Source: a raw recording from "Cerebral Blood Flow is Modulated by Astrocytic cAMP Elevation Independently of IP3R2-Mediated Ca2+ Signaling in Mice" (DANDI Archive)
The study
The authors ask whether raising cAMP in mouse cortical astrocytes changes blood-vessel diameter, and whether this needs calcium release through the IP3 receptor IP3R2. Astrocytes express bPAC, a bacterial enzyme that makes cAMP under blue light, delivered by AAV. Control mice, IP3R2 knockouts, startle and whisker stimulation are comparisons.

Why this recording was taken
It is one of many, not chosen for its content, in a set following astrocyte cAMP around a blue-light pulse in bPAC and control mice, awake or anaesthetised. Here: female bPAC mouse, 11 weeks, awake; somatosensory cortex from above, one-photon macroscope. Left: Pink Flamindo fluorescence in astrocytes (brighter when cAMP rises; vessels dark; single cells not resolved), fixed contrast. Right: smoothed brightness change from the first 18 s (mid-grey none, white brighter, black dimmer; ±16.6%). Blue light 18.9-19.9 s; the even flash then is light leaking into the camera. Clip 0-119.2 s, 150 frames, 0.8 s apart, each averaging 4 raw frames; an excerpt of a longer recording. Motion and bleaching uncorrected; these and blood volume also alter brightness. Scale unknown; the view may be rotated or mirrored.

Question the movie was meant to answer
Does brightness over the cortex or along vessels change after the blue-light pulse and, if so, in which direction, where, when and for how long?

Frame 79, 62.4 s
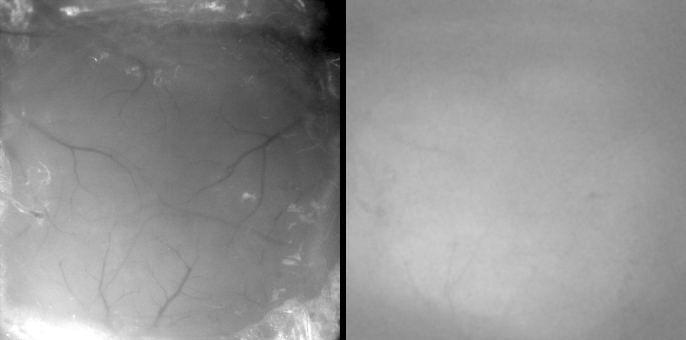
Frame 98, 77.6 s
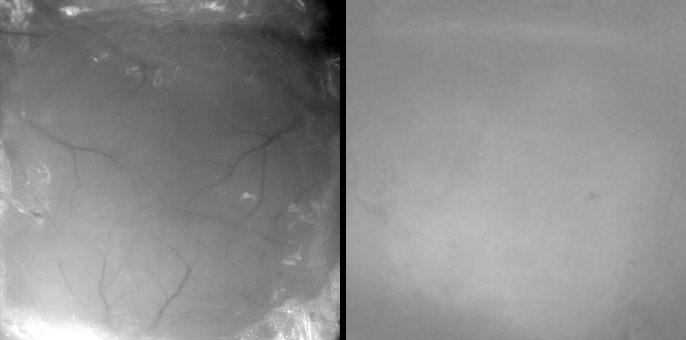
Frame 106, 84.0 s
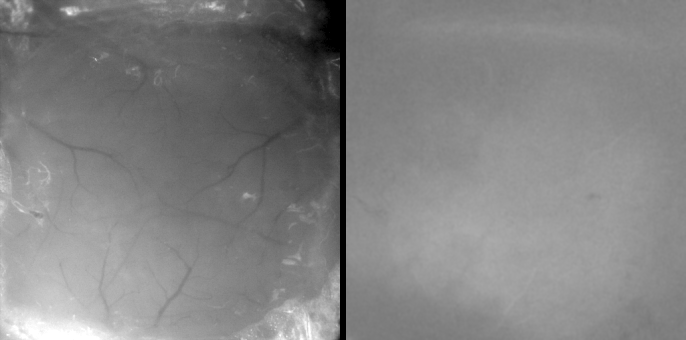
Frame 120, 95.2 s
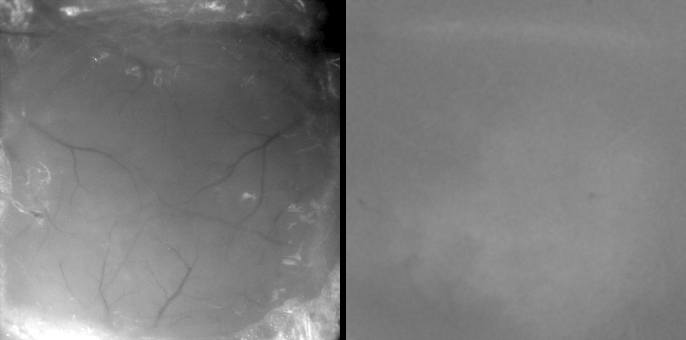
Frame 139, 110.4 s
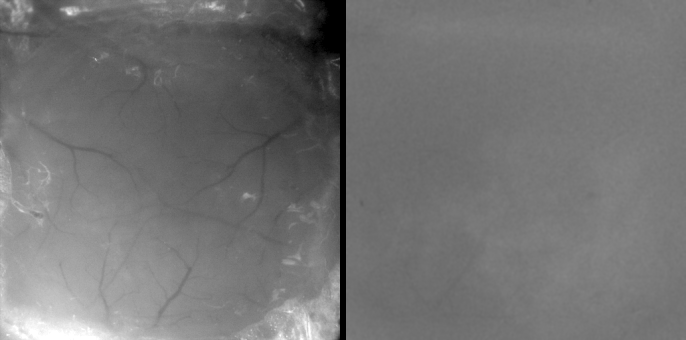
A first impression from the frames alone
Astrocyte signal clears region by region, with a sharp and nearly stationary border. Seen: until about 62 s the brightening fades in place. From about 65-77 s the cortex under one large branch dims ahead of its neighbours. By 81.6-84.8 s it has a fairly sharp, angular edge against cortex still about 3% up. The edge is recognisable at 88.0, 98.4 and 101.6 s in nearly the same place, so it marks regions recovering at different times and not a travelling front. The notes record the same pattern in a second awake recording from this mouse. Established: one-photon light scatters, and a blue beam or viral spread would normally give smooth gradients, so an edge this crisp is hard to get from either alone. Inference: the tissue may be divided by phosphodiesterase or bPAC level, by cortical area, or by a vessel's supply territory. If bPAC's lingering activity or saturated breakdown first holds cAMP above the sensor's range, neighbouring regions could look alike early and separate only late. A regional rise in blood volume could mimic it.

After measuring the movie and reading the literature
Astrocyte cAMP signal fades in fixed cortical patches
In two awake recordings of one mouse, after a flash of light made astrocytes produce cAMP, the glow reporting it faded unevenly: a patch that began brighter than its neighbour went dark about ten seconds sooner, along a border fixed in the tissue, for a reason not yet tested.

What is not established comes first. The cause of this pattern is untested, and its most striking feature, a brighter patch fading before its dimmer neighbour across a fixed border, was present in 2 of 2 awake recordings of one mouse and absent in its 1 anaesthetised recording, which also used a shorter pulse.

When astrocytes carrying bPAC are lit for one second, their cAMP reporter brightens over most of the exposed cortex and takes about a minute and a half to fade. The first reader saw that it fades unevenly, and that is right. Cortex under the left branching vessel begins brighter than cortex to its right (13.0 vs 10.5%) but is darker by 92-96 s (-0.6 vs 1.3%), crossing +1% about 11 s earlier. Between them an edge of 1-2% appears at about 66 s and stays at x132-137. It is absent before the pulse and at that place in the control, and the unsmoothed panel shows it equally.

Only the upper edge stands still. The lower-left margin of the same patch retreats rightward by roughly 90 px between 80 and 100 s in both awake recordings. A gradient of local recovery times would produce this without anything travelling.

The pattern belongs to the tissue. With vessels masked, its fine mottling matches the anaesthetised recording only after a few-pixel shift close to the one that aligns the vessels (r=0.58-0.59 against 0.33-0.34), and matches no other mouse. The anaesthetised edge is weak, though: -0.36 rising to +0.25%. The two other bPAC mice lack this long border but have local reversing edges beside dark spots, which points towards uneven expression or damage as much as towards biology.

Blood remains the main rival. Field-wide fluctuations barely move the edge (-0.06 to -0.10% per 1%), and vessel contrast on the two sides bears no consistent relation to it (r=0.57 in one recording, -0.23 in the other). A slow, local capillary change cannot be excluded without a reference channel.

I infer that neighbouring regions leave a saturated range at different times: the decline speeds up where clearing is early (-0.18 to -0.32 %/s), unlike a simple exponential. Peak brightness would then reflect sensor, and timing the dose and removal of cAMP. Whether bPAC level or phosphodiesterase capacity differs is open.

The paper could not be opened; the record does not mention this. The nearest finding is in mouse heart, where the female apex clears cAMP faster than the base through higher phosphodiesterase activity, despite equal peaks. The cortical border with order reversal is what remains new, in one animal.

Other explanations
1. Regional blood volume (about 22%, as main cause or large contributor). For: blood absorbs near 560 nm; vessel contrast rises 5-19% after the pulse and later falls to 4-9% below baseline in most regions; occlusion varies across cortex; reversal appears awake and not under anaesthesia, as an arousal-linked effect might; in the main movie the left-right vessel-contrast difference correlates with A minus B (r=0.57). Against: that sign means relatively higher left contrast when A is brighter, opposite to dimming by blood, and it is r=-0.23 in the second recording. Field-wide fluctuations, taken as largely haemodynamic, move the edge only -0.06 to -0.10% per 1% in every band tested, so +1% would need a common drop of at least 10%. The control's strongest reversing edge is 0.1%. A slow, local capillary change not sharing that pattern is NOT excluded.
2. Optical or illumination edge, skull shadow or display (about 5%). Against: tissue-fixed across a shifted session, flat before the pulse, also in the unsmoothed left panel. A bone edge fixed to this animal could shape blue dose.
3. Bleaching differences (about 3%). Against: the late difference shrinks again by 119 s; before-pulse slopes are within 0.04 %/s.
4. Travelling wave (about 4%). For: the lower margin moves. Against: the upper edge stays put for over 50 s. A gradient of recovery times also gives a moving margin.
5. Cortical area, barrel field or astrocyte-network boundary: a version of the main explanation (about 5% within it); no map, scale or histology.

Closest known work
PMC9858506 (passages opened): closest in kind. In female mouse hearts cAMP decayed faster at the apex than the base, without regional difference in maximum response or rise time, linked to higher apical phosphodiesterase activity. Same: region-dependent cAMP decay seen late. Different: heart, FRET sensor, noradrenaline, PDE measured and blocked, apex versus base. Left as new: cortex astrocytes, a fairly sharp tissue-fixed border, and the brighter patch fading first, in one mouse and without a tested cause.
PMC5544736 (passages opened): Pink Flamindo with bPAC in HeLa cells; peak and duration depend on blue-light duration; cortical astrocytes by two-photon; Kd 7.2 uM. No regional clearance in what was read.
PMC6981284 (passages opened): two-photon astrocyte cAMP in awake mice; no mesoscale regions in the passages read.
PMC3169605 (one passage opened): PDE3 and PDE10 saturate faster than PDE4 as cAMP rises, HEK293 cells. Mechanism only.
PMC12119086 (passages opened): haemodynamic occlusion is spatially heterogeneous across cortex. Supports the rival.
PMC10487464 (passages opened): related awake thinned-skull macroscope study, blue LED over about 2 x 2 mm; no cAMP imaging in the passages read.

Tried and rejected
- Pure travelling front: rejected for the upper edge (x132-137), but the lower margin does move.
- Amplitude-only explanation: rejected in both awake movies by order reversal; NOT rejected under anaesthesia, where order is kept (rank correlation 0.86-0.92).
- Camera-fixed pattern: rejected by registration, also with vessels masked.
- Product of smoothing, averaging, resizing or excerpting: the step is the same in the unsmoothed left panel. Smoothing can only widen an edge. Four-frame averaging (0.8 s) and resizing cannot make a border lasting tens of seconds. One-photon imaging collapses depth, so a deep or superficial layer difference is possible. The excerpt ends at 119 s, so full recovery is unseen.
- Vessel-contrast difference left versus right: inconsistent between recordings (r=0.57 and -0.23).
- Uniqueness of a reversing edge: not upheld; local ones exist in both other bPAC mice.
- My first report's zero swaps for the anaesthetised movie used a window after its signal had gone; the matched-window value is 3-5%.
- Half-recovery maps are quantised and sensitive to fast fluctuations; some sigmoid fits hit their 66-px width bound. Neither is relied on.

